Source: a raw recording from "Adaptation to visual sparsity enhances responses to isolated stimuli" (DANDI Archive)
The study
The authors image genetically targeted neurons of the motion-vision pathways in living, head-fixed Drosophila viewing light and dark patterns, and ask how these cells adapt to stimulus sparsity, that is, whether contrast changes are rare and isolated or dense.

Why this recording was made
It is one of many, covering several cell types, and was not chosen for what it shows; it may be uneventful. Tm2 cells (OFF-pathway medulla neurons; R28D05-AD, R82F12-DBD split-GAL4) express GCaMP6f, brighter when calcium rises. Female, 2-7 days old; one two-photon plane of the optic lobe, 930 nm excitation. Top panel: fluorescence. Bottom panel: difference from each pixel's median in this clip (grey none, white brighter, black dimmer). The clip is one minute (0-59.69 s, 195 frames, about 0.31 s apart), starting 3.4 min into a 15 min recording; four raw frames are averaged per frame, at a stated 13 frames/s (the file also carries a conflicting rate of 3). Background was subtracted and the images smoothed. Stimulus identity and times and the scale are not recorded; orientation may be rotated or mirrored. Speckle is photon noise, paired black and white edges may be tissue motion, and faint stripes may be stray stimulus light.

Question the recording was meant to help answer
Does calcium in Tm2 neurons change during visual stimulation, where and when, and does the response depend on how sparse the stimulus is?

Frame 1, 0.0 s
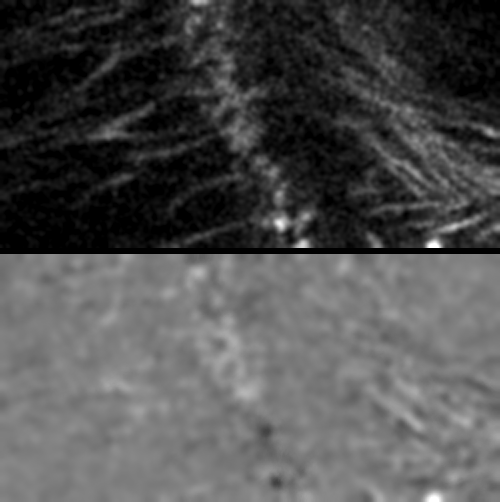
Tm2 neurons carry OFF signals through the fly's motion pathway, one per medulla column, each sending an axon through the inner chiasm to the lobula. From other work, L2 releases acetylcholine when its column darkens. Tm2 then depolarises briefly, voltage-gated calcium channels open, and its terminals excite T5 dendrites, where direction selectivity arises. GCaMP6f reports that calcium with a lag, and averaging to about 0.31 s per frame blurs fast transients. The experiment asks whether isolated and densely packed contrast changes drive these cells differently, as gain adaptation would predict.

In this plane, slender neurites run roughly in parallel toward a band of beaded varicosities, probably one Tm2 arbor layer of the medulla. Beyond a sparsely labelled gap, fibres converge into a bundle, probably axons entering the chiasm. These identities are guesses from shape.

The population sits near its typical calcium level for this minute, since most of the difference panel is grey. Part of the varicose band is modestly above its median while spots farther along are below it, so there is no uniform activation. The paired light and dark edges in the axon bundle suggest slight tissue displacement, which could also explain the bright spot at the margin. One frame cannot link any of this to a stimulus.

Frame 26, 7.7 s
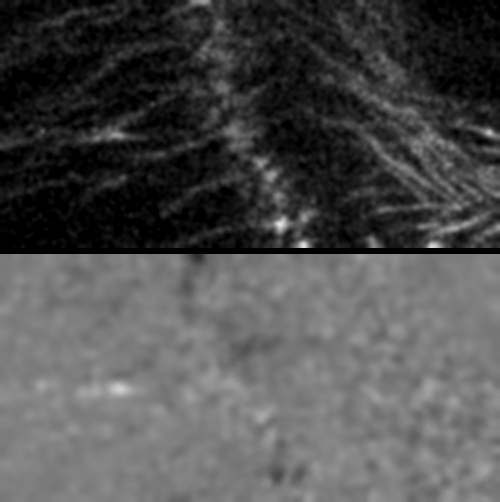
Individual Tm2 cells changed calcium one at a time, as expected from a cell type in which each neuron is centred on one column. From 3.4 s a single neurite brightened; by 3.7 s it had about doubled while the near-end varicosities it reaches rose by about a third, and middle and far arbors stayed near baseline or below. The pair had returned to baseline or below by 4.9 s. Joint brightening along a neurite and its arbor, with no axon change in step, is hard to get from displacement, so this is probably a real calcium transient, perhaps a local darkening relayed by L2. At 2.5 s the forked neurite and the middle arbor that one of its branches reaches had dimmed together, possibly because light reduced tonic calcium entry (in other work, bright bars lower Tm2 calcium [PMC8371135]).

Between 4.9 and 5.8 s nearly the whole band, most neurites and the axons fell below median together, before recovering by about 7.1 s. A change of focus or a shared signal explains that better than separate columns. Now the fork's other branch is about half above its median, with only a weak rise near its arbor; its outline has changed since the start, so a focal shift could contribute. This patchwork would suit spatially varied contrast, but without stimulus times spontaneous activity remains possible.

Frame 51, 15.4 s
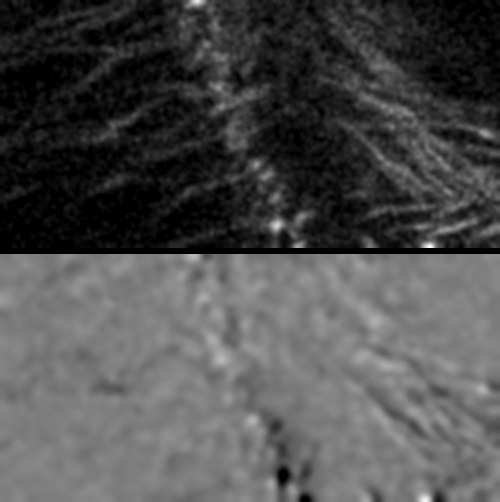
The largest calcium signal so far in Tm2 arbors came from the far end of the varicose band. At 11.7 s one varicosity and its neighbours flared to about half above their median with a surrounding haze; most of the excess was gone by 12.3 s, leaving 10-20% until 12.9 s. That brevity fits a burst of calcium entry, probably through voltage-gated channels after brief depolarisation, followed by extrusion. Earlier, at 8.6 s, the neurite that was active at 3.7 s and the near arbor it reaches rose together again, by about 90% and 50%, and were back near baseline by 9.2 s. The same pair rising twice, while the middle of the band did not follow, suggests that one cell was driven repeatedly.

Another neurite about doubled in a single frame at 10.8 s and flared again at 11.7 s without a matching rise in a middle arbor, so a focal shift may contribute there. The fork branch seen at 7.7 s had faded by 8.0 s.

By 15.4 s, paired edges along varicosities and axons show the tissue displaced toward the neurite side by about a third of a varicosity's width. The far end remains dim when that shift is allowed for, but focus could have changed with it, so lowered calcium is not established. Neither sparsity dependence nor visual origin can be judged.

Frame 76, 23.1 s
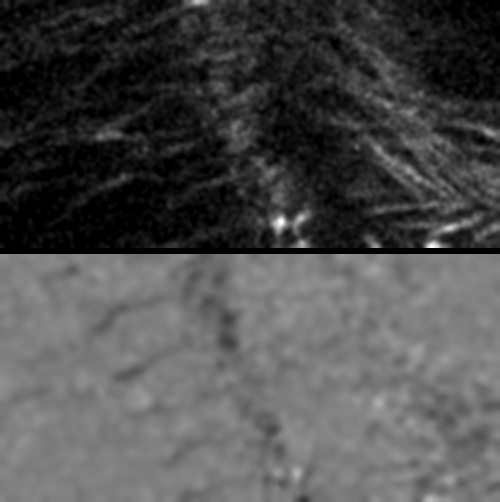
Tm2 calcium varied over larger groups of columns than before, yet one cell again stood out. From 15.1 to 19.4 s the middle and far arbors and the fork sat mostly a tenth to a third below median, with brief recoveries at 16.0 and 17.5 s. At 20.6 s several neurites and the far half of the band rose together, by up to a third. At 20.9 s, as the far arbors settled, near arbors rose by about half with the neurite that was active at 3.7 and 8.6 s; the same pair had flared at 19.4 s. This repeated pairing, out of step with the far arbors, suits local darkening relayed more than once by L2 to one or a few columns.

All of this had ended by 21.5 s. Near arbors and that neurite then fell, and at 23.1 s they are about a quarter and a half below median, while the far tip is close to its median. Brightening there could have withdrawn tonic calcium entry, though several neurite outlines changed too.

The long dim spell is weak evidence for lowered calcium. The tissue stayed displaced toward the neurite side for much of it, strongly again at 17.2 s, and the axons were slightly dim as well, so focus is a serious alternative. Any link to sparsity remains untestable.

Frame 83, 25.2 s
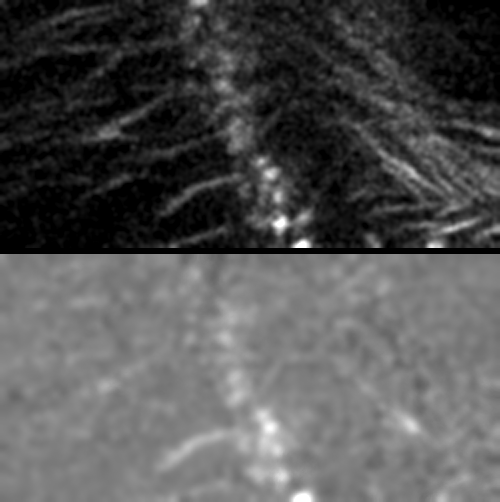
Tm2 calcium rose in two brief, multicolumn episodes. At 23.4 s the middle and far part of the varicose band and one neurite brightened; by 23.7 s the middle had settled, the near end had risen and the far tip was still raised. Most of the band was close to its median by 24.0 s. This staggered order would suit darkening that reached different columns at different times, but two frames cannot establish a moving edge.

The second rise is broader, appearing between 24.9 and 25.2 s. Middle and far varicosities are up together, along with a neurite leading into the far arbors and, for the first time clearly, an axon segment in the bundle. Shared depolarisation, probably from L2 input, could open calcium channels in many cells at once. The lack of matching dark edges along the band argues against sideways movement; a focal shift remains possible, especially for the abrupt spot at the margin. Whether the axon belongs to an active arbor cannot be traced.

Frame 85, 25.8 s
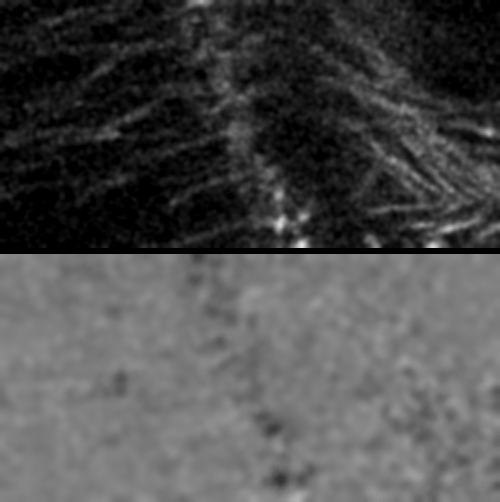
The multicolumn calcium rise in Tm2 ended within about 0.6 s, and its parts faded at different rates. By 25.5 s the neurite leading to the far arbors had lost about half its excess, far varicosities kept nearly half of theirs and one middle arbor kept most, whereas the active axon segment had already fallen close to its median. By 25.8 s the band was near or below median throughout. An axon that loses its signal before the arbors do is not what slow clearance along one cell would give, so that segment may simply have passed through focus.

Calcium channels probably closed as L2 drive ended, letting extrusion and buffering clear calcium. In Tm2 recordings from two other flies of this study, stronger band-wide flashes usually faded over 0.6-1.2 s, so this speed is plausible. Neurite outlines changed too, so focus may exaggerate the fall.

The dips at 25.8 s, about a quarter below median in some far varicosities, are not good evidence for an undershoot. Near arbors, which had hardly taken part, dipped as much, and far arbors had often sat this low since 15 s. They had probably just returned to their prevailing level.

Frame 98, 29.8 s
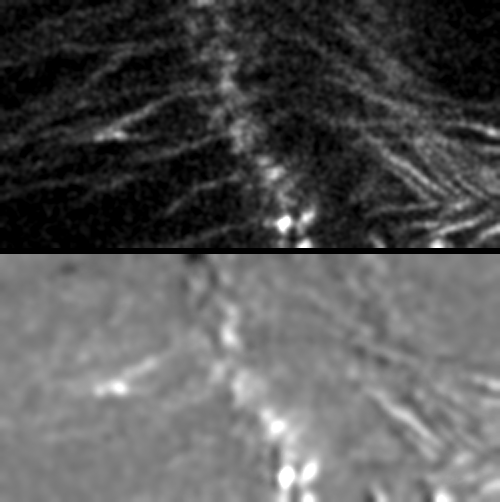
Tm2 arbors moved from a lull into the broadest rise so far. Far varicosities stayed mostly 10-20% below median until 28.3 s, much the level they had held for most of the time since 15 s, so no special withdrawal of tonic calcium entry is needed after the 25.2 s response. At 28.6 s middle and far varicosities rose by about 15-40% with a separate neurite; the middle arbors stayed high at 28.9 s and had largely settled by 29.2 s. The fork was then weakly raised with the arbor it reaches. It climbed to about 80% above median by 29.8 s, when the band was up by 20-60% from its middle to its far end.

Shared darkening relayed by L2 could depolarise many arbors together. That reading suits 28.6-28.9 s best, because the tissue was then near its usual place and the axons barely changed.

At 29.8 s the tissue was displaced about as far as at 15.4 s, but toward the axon side, the near end had dimmed and axons brightened with the arbors. The arbor excess outweighs the edges, so sideways movement alone is unlikely. In two other flies of this study, however, Tm2 arbors flashed much more strongly with little axon change, so a focal shift is at least as likely here as shared visual drive.

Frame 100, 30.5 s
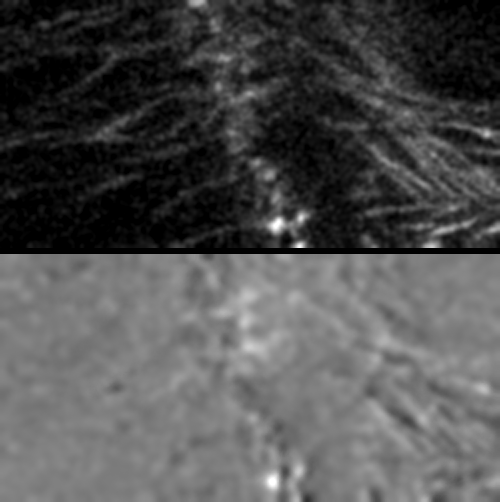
The broad Tm2 signal of 29.8 s collapsed within one frame as the tissue returned to its usual place: by 30.2 s the varicosities and axons were essentially at their median, and the forked neurite kept only a faint excess. In two other flies of this study, Tm2 flashes usually left a tail of 0.6-1.2 s as channels closed and extrusion cleared calcium. Such a simultaneous loss from arbors, neurite and axons therefore more readily suggests tissue briefly moving through focus, although a mixture of calcium and movement remains possible.

By 30.5 s the tissue had moved the opposite way: far varicosities and axons sit displaced toward the neurite side, leaving paired edges. An oblique process also appears beside the middle of the band, so the plane probably changed depth too, perhaps because the fly moved. The apparent rise in near and middle arbors disappears when the shift is allowed for, so it cannot be called calcium entry, nor can the dark axon strips be called a calcium fall. No effect of stimulus sparsity can be judged.

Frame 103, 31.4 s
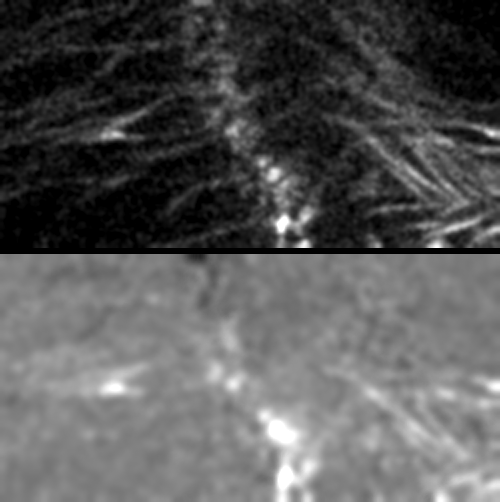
Tm2 arbors in the far part of the varicose band gained signal over about 0.9 s, while the near part went the other way. Far varicosities were already about 40% above median at 30.8 s, held at 31.1 s and reached about 80% by 31.4 s, when the forked neurite also flared. Near arbors lost their brief excess by 31.1 s and the near tip fell below its median; the middle arbors kept a modest rise.

A stepwise rise suits calcium entering faster than it is cleared, perhaps because L2 drive was repeated or prolonged in the far columns. The opposite change at the near end argues against one uniform drive to all columns.

Movement is the main rival. The tissue drifted toward the axon side over these same frames, and several axons climbed with the arbors, from about 10-15% at 30.8 s to 30-40% at 31.4 s, whereas axons barely followed much stronger arbor flashes in two other flies of this study. Much the same structures lit up at 29.8 s, when the tissue was displaced the same way. A tilt through focus could raise the far end and lower the near end together, so only part of the far excess can be credited to calcium.

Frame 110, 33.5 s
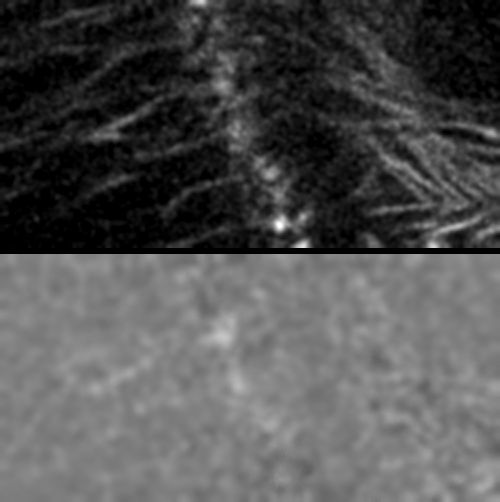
Tm2 arbors at the far end kept a raised signal longest, with many other structures joining them until all faded together. The far tip was strongest at 31.7 s, still high at 32.0 s and declined by 32.6 s, but neighbouring far varicosities stayed about 60-70% above median until 32.9 s. The fork dipped at 32.0 s, then recovered to about half above its median. At 32.3 s one neurite abruptly tripled, and the middle arbors rose with neurites running toward them, staying up until 33.2 s. By 33.5 s only weak excess remained, mainly in middle arbors and one fork branch.

The signal therefore did not leave the far arbors as it reached the middle ones; it mostly broadened. Only the early decline of the tip fits a far-to-middle order, which a dark edge crossing neighbouring columns could give. Repeated L2 drive could also keep calcium entering the far arbors for about two seconds.

Axons stayed raised too, mostly by 10-35% until 32.9 s apart from a dip at 32.0 s, and the tissue stayed displaced toward the axon side until 33.2 s. The signals fell as it returned. A held focal position could thus support much of the plateau, with local calcium changes, such as those of the tip and the single neurite, on top.

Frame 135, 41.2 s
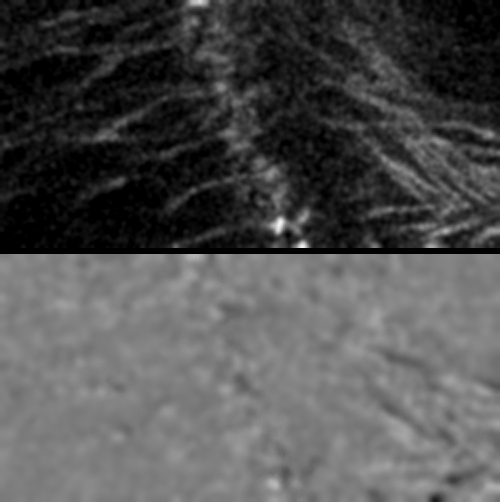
Tm2 cells in the far and middle columns produced several separate rises, the strongest in the far arbors coming at 39.4-39.7 s. At 36.0 s middle and far varicosities rose by about 35-45% with the neurites reaching them, and a faint process from the middle arbor ran across the gap toward raised axons. The path looks continuous, so depolarisation may have carried calcium entry along one cell. However, the tissue was displaced toward the axon side, and the same process had brightened during the displaced plateau of 31.7-32.3 s, so it may partly have come into focus. Weaker excess continued to 36.9 s. One neurite flared nearly threefold at 35.4 and 36.9 s, too briefly to tie to an arbor.

By 37.8 s the middle arbors were below median. At 38.2 s a far varicosity and the neurite leading to it rose together, by about 60-75%, and at 39.4-39.7 s they did so again as middle arbors joined. The axons gained less than 20% and the tissue was close to its usual place, so these are better candidates for local calcium entry, probably driven by L2. Near arbors rose modestly at 40.0 s as the far ones settled.

At 41.2 s paired edges indicate a small tissue shift, not a calcium fall. Sparsity remains untestable.

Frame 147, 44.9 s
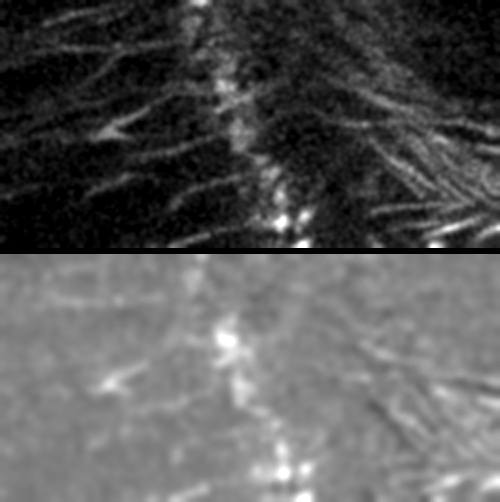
Tm2 cells went from a quiet spell into a run of brief rises, ending with a strong one across middle and far columns. Near arbors sat about a fifth below median from 41.5 to 43.1 s, perhaps because tonic calcium entry was low there, while the far arbors fluctuated about their median. At 43.4 s middle and far arbors, the fork and several neurites rose together by about 20-45% for one frame. At 44.0 s one middle arbor and the fork rose by about half while the far tip hardly changed. One fork branch runs toward that arbor, so they may belong to one cell, probably driven by darkening in its own column.

By 44.9 s the same middle arbor was about three-quarters above its median, far varicosities were up by 30-50%, and the fork, other neurites and some axons were brighter. Shared darkening relayed by L2 could open calcium channels in many cells this quickly, and the arbor excess has little dark flanking.

Movement may exaggerate the rise. The tissue lay somewhat toward the axon side in most frames from 44.0 s, paired edges mark the axons, and the fork and neurites look sharper, as at 29.8 s. The middle arbor's excess far outstrips the change in the axons, so it is the firmest sign of calcium here. How long the arbors stay raised will help separate these.

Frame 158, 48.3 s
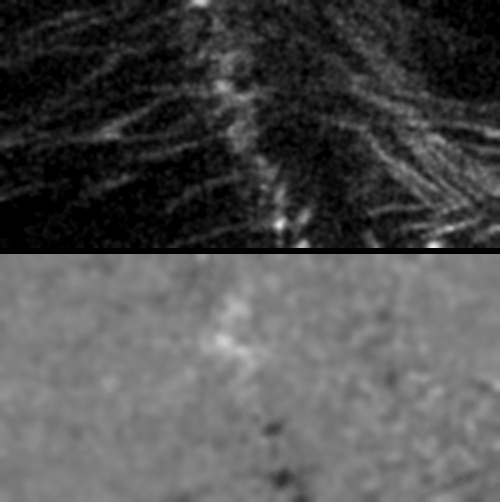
Far Tm2 arbors held a raised signal through about 3 s of fluctuating activity, while the middle arbors followed a different course. Far arbors stayed above median in every frame to 48.0 s and peaked at 47.1 s, about 60-80% up with a neurite leading into them. Renewed L2 drive could have reopened calcium channels before extrusion had finished.

The middle arbor strongest at 44.9-45.2 s had faded by 46.2 s as one farther along brightened; both were raised by 46.8-47.7 s, and at 48.0 s the first was highest, about 85% above median, as the far arbors declined. It was still a third above median at 48.3 s with the far arbors at or below theirs. These differences between neighbours suit columns driven at different times and are hard to get from one common focal change.

The common plateau is less secure. The fork faded only briefly, at 45.8-46.2 s, before recovering to about half above its median; axons were raised in almost every frame; and the tissue stayed displaced toward the axon side, except at 45.8 s. Between 48.0 and 48.3 s it returned to its usual place and the far arbors, most neurites and axons lost their excess in one frame. A held focal position could therefore account for much of the plateau and its end. Sparsity remains untestable.

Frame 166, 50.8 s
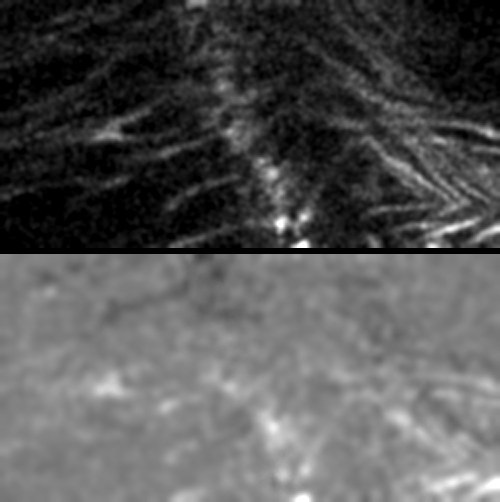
Tm2 arbors went through short, repeated rises, with middle and far columns first out of step and then together. One middle arbor, already raised at 48.3 s, reached about half above its median at 48.6 s while the far ones had barely recovered from their dip. The tip had risen by about a quarter at 48.9 s as the middle faded, and by 49.2 s far varicosities were up by up to a third. Edges moving across columns could do this, but so could independent columns, and each step is only a frame or two long.

Both groups returned to about median at 49.5 s, rose together by about 30-45% at 49.8 s and were near or below it by 50.5 s, apart from a far tip that stayed up at 50.2 s. Repeated L2 drive with clearance between could produce such pulses. However, axons rose and fell with the 49.8 s pulse, and band-wide Tm2 flashes in two other flies of this study usually took 0.6-1.2 s to fade, so movement through focus probably shapes these briefer ones.

At 50.8 s far arbors rose by up to about half with the fork, other neurites and axons, while near arbors and a neurite beside them stayed dim. Some cells were probably driven, but the sharper axons and fork suggest a tilt through focus too, so axonal calcium entry is uncertain.

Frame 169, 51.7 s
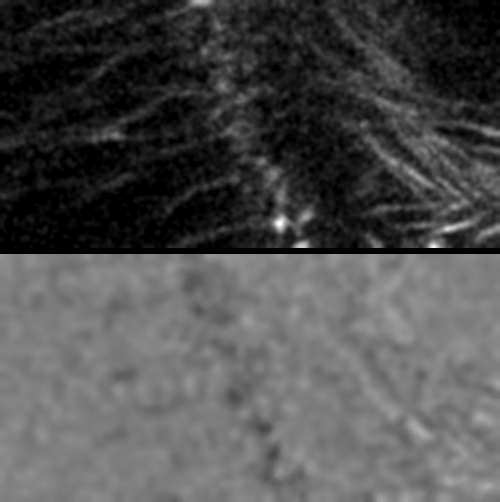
Tm2 arbors in the far columns held a strong signal for about 0.9 s, then lost it almost at once. Far varicosities were about 45% above median at 50.8 s and 65% at 51.1 s, and the tip reached its highest at 51.4 s, with a neurite running toward them up by 60-70%. Continued L2 drive could admit calcium faster than extrusion removed it. Near arbors stayed below median, so any drive was not shared by all columns.

The fork dipped at 51.1 s before flaring at 51.4 s, so not everything moved together. Even so, the tissue was displaced toward the axon side at 51.1 and 51.4 s, by about a fifth of a varicosity's width, and several axons were raised by 20-35% across these frames. The pattern of bright far end, dim near end and bright axons matches 31.4 s, so a tilt through focus probably contributes much of it.

By 51.7 s the tissue had moved most of the way back, middle and far arbors had dropped slightly below median and the fork had lost its excess. Channel closure and clearance may contribute, but stronger Tm2 flashes in other flies of this study usually faded over several frames, so focus probably explains most of this abrupt loss. The axon traces are back near median, with a dark edge beside one that suggests slight displacement.

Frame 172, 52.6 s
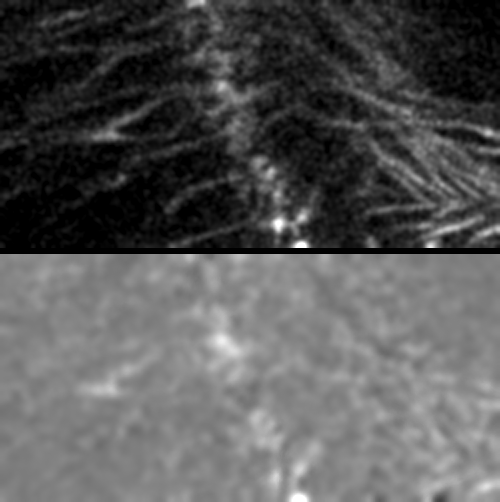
Tm2 signal recovered within a frame of the 51.7 s collapse, and a middle arbor then overtook the far ones. By 52.0 s one compact far varicosity, the far tip, the fork and several axons were raised, while near arbors stayed below median. Across the far varicosities the excess then hardly changed, at about 30%, although the compact spot became a diffuse patch by 52.6 s. A middle arbor meanwhile built up in two steps, from about 20% to 55% above its median, and became the brightest part of the band. Near arbors returned to about median last.

The steady climb of one middle arbor suits calcium entering that column faster than it was cleared, perhaps under L2 drive, and it did not require the far arbors to fall. A dark edge crossing the columns is possible but not shown. The fork branch that runs toward the active middle arbor is raised with it at 52.6 s, as at 44.0 and 44.9 s, so they may belong to one cell; the other branch peaked earlier.

The tissue drifted toward the neurite side over these frames, opposite to its displacement at 51.4 s. That can explain the spreading far spot and the recovery of the near end. The abrupt return of fork and axons also suggests refocusing, so axonal calcium remains uncertain.

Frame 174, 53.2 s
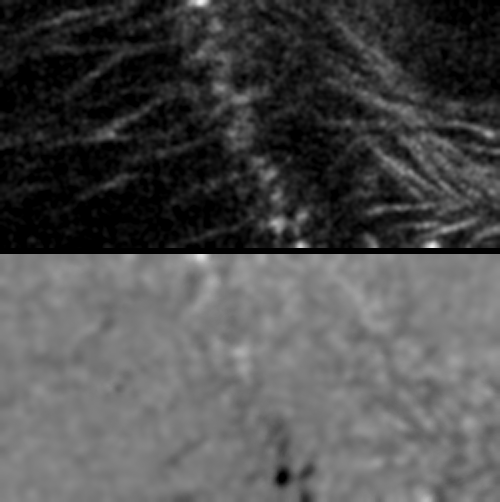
Tm2 cells lost their signal in middle and far columns, and the far arbors then sank below their usual level. By 52.9 s the middle arbor that had been brightest was back near its median, as was the fork. Their joint loss is compatible with one cell, but arbors, neurites and axons all faded in that same step, so it cannot show that they are connected, and movement through focus probably shares in it.

The far varicosities were slightly below median at 52.9 s and 15-25% below by 53.2 s, after the fork had already settled. Channels probably closed as any L2 drive ended, and brightening in those columns could then have cut tonic calcium entry; other work has seen Tm2 calcium fall when a bright bar appears [PMC8371135]. But the tissue was displaced toward the neurite side throughout, and far arbors had sat about this low through much of the first 28 s, often with the same displacement. A neurite running toward the far arbors also faded while another sharpened. The dip is therefore weak evidence for a response below baseline.

One middle arbor is barely above median at 53.2 s, too little to call a new response. Paired edges at the near end fit the displacement, and axon changes are mixed.

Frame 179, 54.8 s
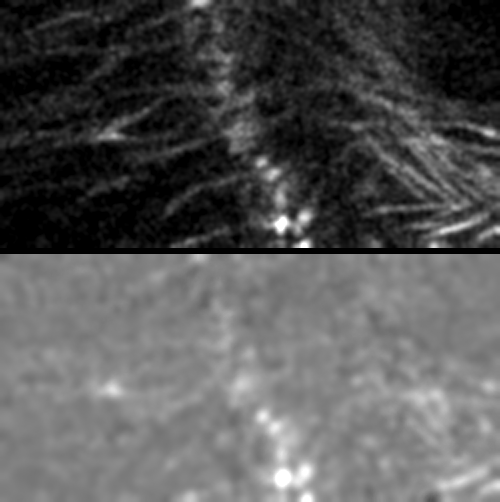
Tm2 arbors at the far end rose from slightly below median to a strong signal that then took in their middle neighbours. Far arbors were still near or a little below median until 53.8 s, but the tissue remained displaced toward the neurite side, so the low level need not mean withdrawn tonic calcium entry. By 54.2 s the far tip was about a quarter above median; it rose to about a third at 54.5 s as the middle arbors lost a weak rise, and to about half by 54.8 s, when the far varicosities, the chain leading toward the middle and one middle arbor were all bright.

The tip's three-step climb suits calcium building under continued L2 drive. A separate neurite more than doubled at 54.2 s and had nearly settled by 54.5 s, whereas the fork brightened clearly only at 54.8 s, so these structures were not following one signal.

The final spread is less certain. The tissue moved steadily toward the axon side from 53.8 to 54.8 s, as in earlier bright spells, and several axons brightened by about 15-25% with the band. None can be traced to an active arbor. Recruitment of more columns and a changing focus could both have contributed, and the tip's earlier, separate rise is the better evidence for calcium entry.

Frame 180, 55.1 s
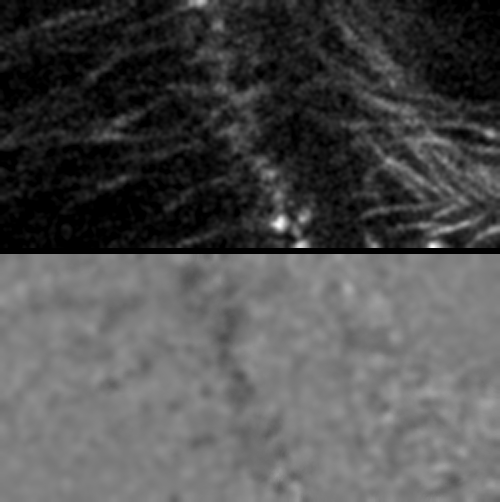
Tm2 arbors lost the signal that had just spread from far to middle columns, and the whole band dropped to or below its usual level in about 0.3 s. The chain of far varicosities is now slightly below median, the fork has lost its excess, and the far-side axons are back near median with only fine mixed edges.

L2 drive may have ended, letting channels close and extrusion clear calcium. However, Tm2 flashes in two other flies of this study usually took 0.6-1.2 s to fade, with little change in the axons. A full loss across arbors, neurite and axons in one frame, as the tissue moved back toward the neurite side, is more like a change of focus, and several neurites faded while another sharpened.

The dimmest arbors are near and middle ones, not the far ones that were most active. Reduced tonic entry in those columns could cause this, but so could a tilt through focus.

